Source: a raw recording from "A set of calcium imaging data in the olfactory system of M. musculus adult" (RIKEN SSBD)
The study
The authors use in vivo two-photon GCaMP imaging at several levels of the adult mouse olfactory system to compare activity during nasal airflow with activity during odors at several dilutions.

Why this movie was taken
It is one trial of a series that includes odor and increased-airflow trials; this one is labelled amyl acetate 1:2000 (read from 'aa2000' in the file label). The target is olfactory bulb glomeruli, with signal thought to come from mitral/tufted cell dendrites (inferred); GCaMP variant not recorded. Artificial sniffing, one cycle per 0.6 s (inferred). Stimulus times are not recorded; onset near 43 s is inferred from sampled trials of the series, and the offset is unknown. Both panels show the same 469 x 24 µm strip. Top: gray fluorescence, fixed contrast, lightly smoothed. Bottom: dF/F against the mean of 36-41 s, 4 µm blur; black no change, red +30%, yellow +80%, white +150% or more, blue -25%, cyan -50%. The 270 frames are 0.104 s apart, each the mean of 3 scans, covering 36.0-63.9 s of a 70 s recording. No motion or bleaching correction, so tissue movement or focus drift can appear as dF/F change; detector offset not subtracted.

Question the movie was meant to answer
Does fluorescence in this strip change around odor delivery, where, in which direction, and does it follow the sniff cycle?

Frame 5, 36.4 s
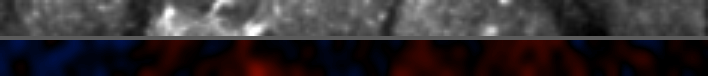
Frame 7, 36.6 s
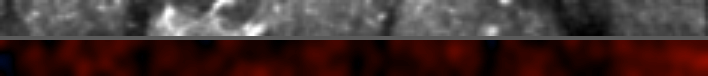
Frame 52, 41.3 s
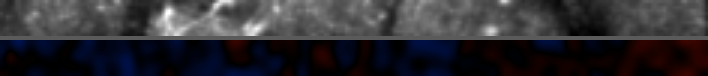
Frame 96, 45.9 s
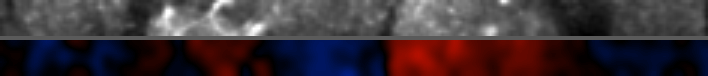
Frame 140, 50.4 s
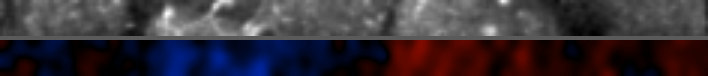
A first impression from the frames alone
The bright territory's dip precedes strong excitation next door and ends as that excitation arrives. The bright territory slides from about 42.7 s to about -17% at 44.0 s, when the other glomerulus shows only a weak rise, then returns to baseline by 44.4 s just as that glomerulus jumps to about 28%. The kymograph shows the abrupt recovery. This order is the reverse of what inhibition by the active glomerulus predicts. It could reflect a change in flow before odor arrives, early odor suppression of receptor input, inhibition from a glomerulus outside the strip, or a spontaneous dip (inference). The rapid rebound argues against bleaching.

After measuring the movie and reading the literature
Two bulb patches dim for one sniff
In the one odor trial available, two neighbouring patches of a mouse olfactory bulb dimmed for about one sniff as the response began, while a patch to their left brightened, and they recovered at the next sniff, when the main odor-responding patch became strongly active; why they dimmed is untested.

The tests that would settle this, repeated odor trials, blanks, valve and flow traces and a wider field, cannot be run. The evidence is one event, in 1 of 1 odor trials and 0 of 1 airflow trials, and in 2 of 5 territories.

The event is visible. The bright-dendrite territory reads -21 to -24% at 43.7-44.1 s and is back at baseline at 44.4 s, while the odor glomerulus goes from about 8% at 44.1 s to 50% at 44.4 s. Of 30 sniff cycles this is the deepest isolated dip, 11.4 against 5.0 for the next, and the middle territory dips in the same cycle, also its deepest. The cycle was picked after seeing it, so this is not a significance test.

The slide from 42.7 s cannot be sized: seven baselines give -1.8 to -11.4%, whereas the later dip is negative in all seven. Other territories are low then too, and the tissue moves by about 0.22 um.

The first reader missed the leftmost territory, which has its largest transient at 43.57-43.67 s, just as the bright one falls. Which came first is not resolved within one averaged frame. The bulb was therefore already responding during the dip. In the airflow trial the left territory responds far more strongly, at the same clock time, yet the bright one is excited, and outside the event the two correlate positively in 6 of 6 windows. Both count against simple inhibition by that neighbour.

Recovery falls on a sniff peak shared by other territories, so one sniff may clock both recovery and odor excitation (inference). The first reader's order does argue against inhibition by the odor glomerulus.

Measurements against a neural reading: at 44.09 s the bright territory's image match is the second lowest of 270 frames, and its sharpness is low. Lateral motion is too small to explain the dip, and neighbours are not decorrelated, but a local focus change or unequal dimming of processes remains. The baseline includes drift, which exaggerates amplitude; averaging and excerpting could not create the rebound but hide fine order and most of the spontaneous record.

My reading, about 50%, is a brief stimulus-onset suppression of ongoing activity. Its mechanism, whether receptor input, airflow or circuit, is untested; chance on a drifting baseline is the chief alternative. The nearest paper I opened, PMC6597857, already reports suppression linked to inhalation of odor or clean air. Only the one-sniff timing is left as possibly new. The likely source paper could not be read.

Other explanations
Rivals 1, 2 and 5 are origins within the 0.5; 3 and 4 are alternatives to it.
(1) Inhibition from R1 or an unseen early glomerulus. For: R1 rises as BRIGHT falls. Against R1: in the airflow trial R1 reaches 88% while BRIGHT rises to about 40%; R1-BRIGHT correlations are positive in 6 of 6 windows outside the event (0.11-0.50); at R1's 55.9 s transient BRIGHT is only slightly lower. R1 specifically about 0.08; unseen source untested.
(2) Flow or pressure change at valve switching. For: R1 is strongly airflow-responsive in the other trial and has transients near apparent odor onset and offset. Against: a simple flow decrease should also lower R1, and the right territory is near baseline by 43.9 s. About 0.15.
(3) Chance fluctuation on drift. For: n=1, drift about 2%/s by the linear fit. Against: deepest isolated dip of 30 cycles in both territories, at stimulus onset. About 0.3.
(4) Motion or focus. For: the low image match and sharpness at 44.09 s. Against: lateral shift too small, neighbours not decorrelated, opposite signs across territory borders. About 0.2.
(5) Inhibition by the odor glomerulus. Against: BRIGHT begins to fall at 43.57 s, before its weak rise at 43.78 s, and recovers as it peaks. About 0.03.
(6) Bleaching: cannot rebound in 0.4 s, though it may contribute to the drift.

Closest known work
Nearest opened: PMC6597857 (passages), two-photon GCaMP with artificial inhalation. Same: inhalation-linked suppression in mitral and tufted cells, including by clean air alone, possibly through removal of basal drive. Differs: inhalation-triggered averages at 0.25 Hz, mostly single cells; the passages read describe no dip limited to the first stimulated sniff.
PMC8059884 (opened, passages). Same: suppressive and biphasic odor responses in mitral/tufted glomeruli; calcium suppression nearly always accompanied by reduced glutamate. Differs: averaged trials, not this sequence in the passages read.
PMC11908152 (opened, passages). Same: glomeruli excited or suppressed by odor, with more suppression when excitation is stronger. Differs: concentration dependence, not onset order.
PMC7335155 (not opened, search result): antagonism at receptor neurons.
Inagaki et al. 2020, Cell Rep 31:107814 (not opened, no PMC id, citation): inhibition in receptor neurons in vivo.
Left as possibly new: only the timing, one sniff at onset with release on the next, in one trial.

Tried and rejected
Phase-correlation registration failed its synthetic-shift control; replaced by a brute-force search that passed. My first draft rejected the slide from 42.7 s on one linear baseline; six other baselines give -1.8 to -11.4%, so it is now 'uncertain'. 'Confined to BRIGHT' rejected. R1 as a general inhibitor of BRIGHT disfavoured. The airflow trial's apparent dip near 43.3 s in a check mostly reflects a 6 s mean containing the later response. Repeated frames: none (smallest frame difference 0.019, median 0.023). Quadratic baselines extrapolate poorly (they leave the middle territory at -19% after rebound) and were not used for amplitude. Excerpting and processing: the dF/F baseline (36-41 s) includes the drift and lowers all later BRIGHT values, so it exaggerates the dip and could create part of the early slide, but not a 0.6 s dip and rebound, which is also in the gray panel. Averaging 3 scans blurs order below 0.1 s. The 4 um blur can mix only adjacent edges. The 24 um strip hides other glomeruli, and the excerpt omits 0-36 s, so spontaneous dips are poorly sampled.

